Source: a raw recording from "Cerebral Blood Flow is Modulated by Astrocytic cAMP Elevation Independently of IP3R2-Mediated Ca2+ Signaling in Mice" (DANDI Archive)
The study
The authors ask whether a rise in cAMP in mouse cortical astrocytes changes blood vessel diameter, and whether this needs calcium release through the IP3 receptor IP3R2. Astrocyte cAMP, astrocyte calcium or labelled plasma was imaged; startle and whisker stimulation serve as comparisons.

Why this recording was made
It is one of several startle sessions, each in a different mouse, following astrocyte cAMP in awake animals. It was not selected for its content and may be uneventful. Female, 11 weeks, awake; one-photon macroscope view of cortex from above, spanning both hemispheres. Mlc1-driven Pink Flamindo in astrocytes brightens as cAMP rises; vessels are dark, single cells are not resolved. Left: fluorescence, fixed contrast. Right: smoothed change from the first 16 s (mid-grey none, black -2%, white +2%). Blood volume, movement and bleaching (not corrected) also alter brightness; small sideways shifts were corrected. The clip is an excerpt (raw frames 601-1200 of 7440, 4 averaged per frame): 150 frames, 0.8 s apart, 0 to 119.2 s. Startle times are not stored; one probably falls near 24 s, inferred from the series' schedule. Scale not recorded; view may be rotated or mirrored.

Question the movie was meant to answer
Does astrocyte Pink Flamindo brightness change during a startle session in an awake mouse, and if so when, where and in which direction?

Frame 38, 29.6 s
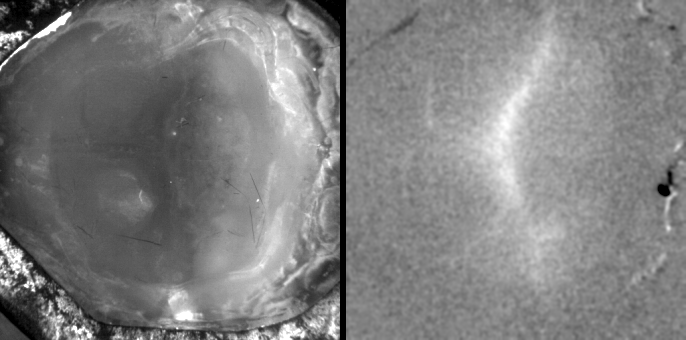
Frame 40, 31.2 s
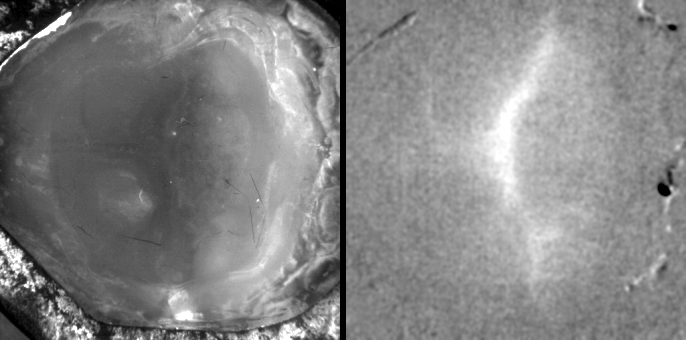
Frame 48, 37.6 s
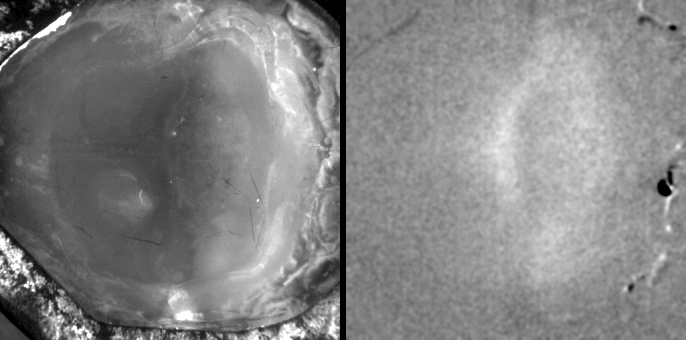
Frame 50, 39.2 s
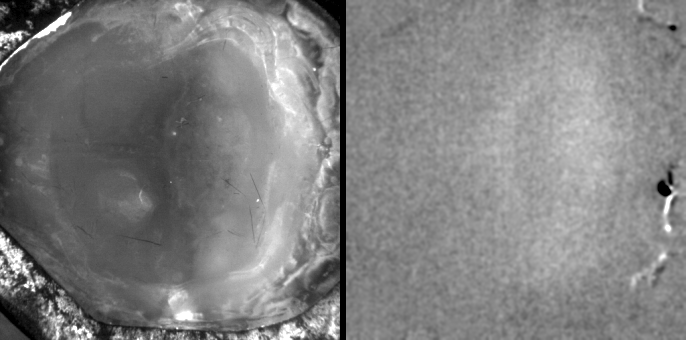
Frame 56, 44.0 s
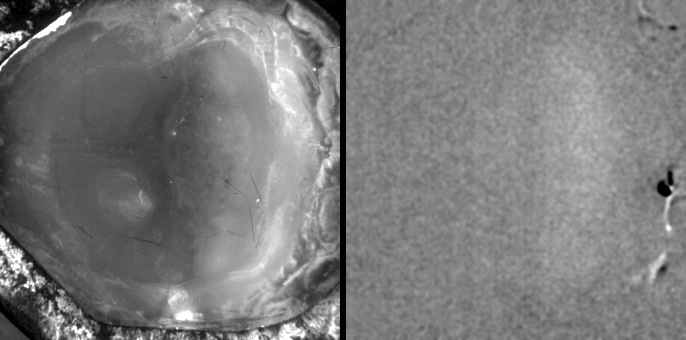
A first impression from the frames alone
Delayed, diffuse glow behind the sinuses outlasts the venous signal and the cortical rise. Seen: a broad brightening grows from about 30 s, peaks near 1.0% at 36.8 s, stays visible after the sinuses fade at 39-44 s, and reaches reference by about 97 s. Cortex shows no matching plateau. Known: noradrenaline acting on beta receptors can raise astrocyte cAMP over seconds. Inference: this is the best candidate for a glial cAMP response, and would place it in hindbrain or midbrain glia rather than in the cortical astrocytes the study targets. A regional fall in blood volume remains an equal rival, because the glow's short bumps are shared with cortex.

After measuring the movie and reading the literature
Slow cerebellar glow after startle in mice
After a probable startle, a band at the back of the mouse brain, probably cerebellum, slowly brightens and takes a minute or more to fade while the cerebral cortex changes much less; five of five mice show it, but no test available here can tell a cAMP rise in glial cells from a slow fall in local blood.

Astrocytes and their cerebellar relatives, Bergmann glia, are both reached by noradrenaline released during alarm. The question is whether their cAMP rises after a startle. No movie here has a haemoglobin channel, an inert fluorophore or a drug block, so cause cannot be settled; what can be settled is whether the signal is there.

It is. In this mouse the first event, near 23 s, is a fast Y-shaped brightening along the venous sinuses that also touches cortex, most simply a fall in blood content. A second, slower event follows behind the sinuses. It peaks at 1.06% at 36.8 s and is at reference by about 97 s, while cortex is at 0.04% by 48 s. With the fast part removed it peaks near 40 s at 0.6% and halves by 73 s. Motion, saturation, repeated frames and display scaling do not explain it. Tissue just behind the sinus returns by 72 s, so the lasting glow is probably cerebellum and not colliculi.

It repeats in five of five startle mice: at 70-78 s the band exceeds cortex in each, and shifting the regions does not change this. Its duration varies, and other2 is the noisiest case.

The slow part has its own pattern. In the main movie four of four later brief bumps lift band and cortex at a ratio of about 2 and leave no tail, whereas the slow glow has a ratio above 5. That separates it from sinus light, but not from a local vascular response in cerebellum.

The vessel test, which could have separated them, was mixed. If the tissue itself brightens, vessels should lag it. They did at 89-99 s in two of four usable mice, did not in the other two, and went the other way in other2 at 48-52 s. Strong later events in one mouse added no glow. Inert GFP can shift by about 1% with behaviour, and the sensor responds to pH. I give a glial cAMP rise and a slow regional fall in blood equal odds, about 42% each.

The nearest paper opened, Oe et al., found that an air puff gives calcium but no significant cAMP rise in cortical astrocytes, in line with the weak cortex here. Bergmann glia show calcium on locomotion and air puff. No paper found in ten limited searches reports startle-linked cAMP in cerebellar glia of awake mice, and the source paper was not reachable.

An inert red fluorophore in the same mice, or green reflectance alongside, averaged over all startles, would decide. If the band persists there, this is cerebellar blood.

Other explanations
1. Prolonged regional fall in cerebellar blood volume, about 42%. For: 0.4-2.3% is a typical haemodynamic size; slow band and cortex traces correlate at 0.76-0.93 after 36 s; other2 and other5 dip below baseline straight after startle; tissue and vessels brighten alike in other3 and other6. PMC12119086 reports about 1% apparent changes in inert GFP, differing between regions. Against: different band-to-cortex ratio from the brief bumps; late sinus at baseline in main, other2 and other3. These do not exclude a local vascular response. Reflectance imaging decides.
2. pH or other non-cAMP change in the red sensor, about 10%. Pink Flamindo brightness depends on pH (PMC5544736). Untested.
3. Posture, axial focus, muscle or scattered light, about 6%. Against: lateral shift negligible in main, band in the same place in five mice. Axial shift and lateral shift in the others were not measured.
4. A cAMP rise everywhere, visible only where the sensor is strong: a modifier of the first explanation. The band is brighter than cortex (2401 v 2118 counts), but band and cortex differ 13-fold in counts at 44-51 s. Expression was not measured.

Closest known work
Nearest, opened in passages: PMC6981284, Oe et al. 2020. Same: Pink Flamindo in awake mice, startle-type stimulus, slow cAMP after prolonged noradrenergic activity. Differs: two-photon in auditory cortex; a 10 s air puff gave no significant cAMP rise (F/F0 104.0 +/- 1.7%); no cerebellar imaging in the passages read. Left as new: a slow Pink Flamindo-channel rise over probable cerebellum after startle, cause unproven.
PMC7710743 (opened, passages): locomotion and air puff activate Bergmann glia calcium in awake mice, through alpha1A receptors. Same: probable cells and arousal trigger. Differs: calcium, not cAMP.
PMC5544736 (opened, passages): makes Pink Flamindo; drug-evoked responses in cortical astrocytes in vivo; pH dependence.
PMC12119086 (opened, passages): inert GFP changes with behaviour; the main caution.
PMC13355343 (not opened, abstract only): noradrenaline raises cAMP in olfactory bulb astrocytes.
PMC10487464 (opened, passages): astrocyte signalling and blood flow; nothing on cerebellum or cAMP in the words searched.

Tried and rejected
Rejected as causes: display scaling, repeated frames, saturation, lateral motion in main; bleaching (wrong sign); optical echo of the sinus; simple scaling with baseline brightness; choice of region.
Measurements against my reading: vessel/tissue ratio unhelpful in other3 and other6, reversed in other2 at 48-52 s, unusable in main; in the first vessel mask the fast brightening of other2 was also weaker on vessels (3.46 v 4.01%), so weaker vessels are not by themselves a sign of tissue signal; high slow correlation with cortex; large sinus rises in other3 (54.4 s, +3.4%; 104.0 s, +4.2%) left no added band glow (-0.45, -1.09%), so the response does not follow every strong event, while the 84.8 s event in other2 did (+0.94%, cortex +0.21, sinus +0.54); in other5 pre-startle bumps, the band stayed up with cortex and sinus.
Full regression on sinus and both cortical areas explained 75% of the band with cortex coefficients of opposite sign, so it was set aside. Averaging over startles was impossible without the full recordings.

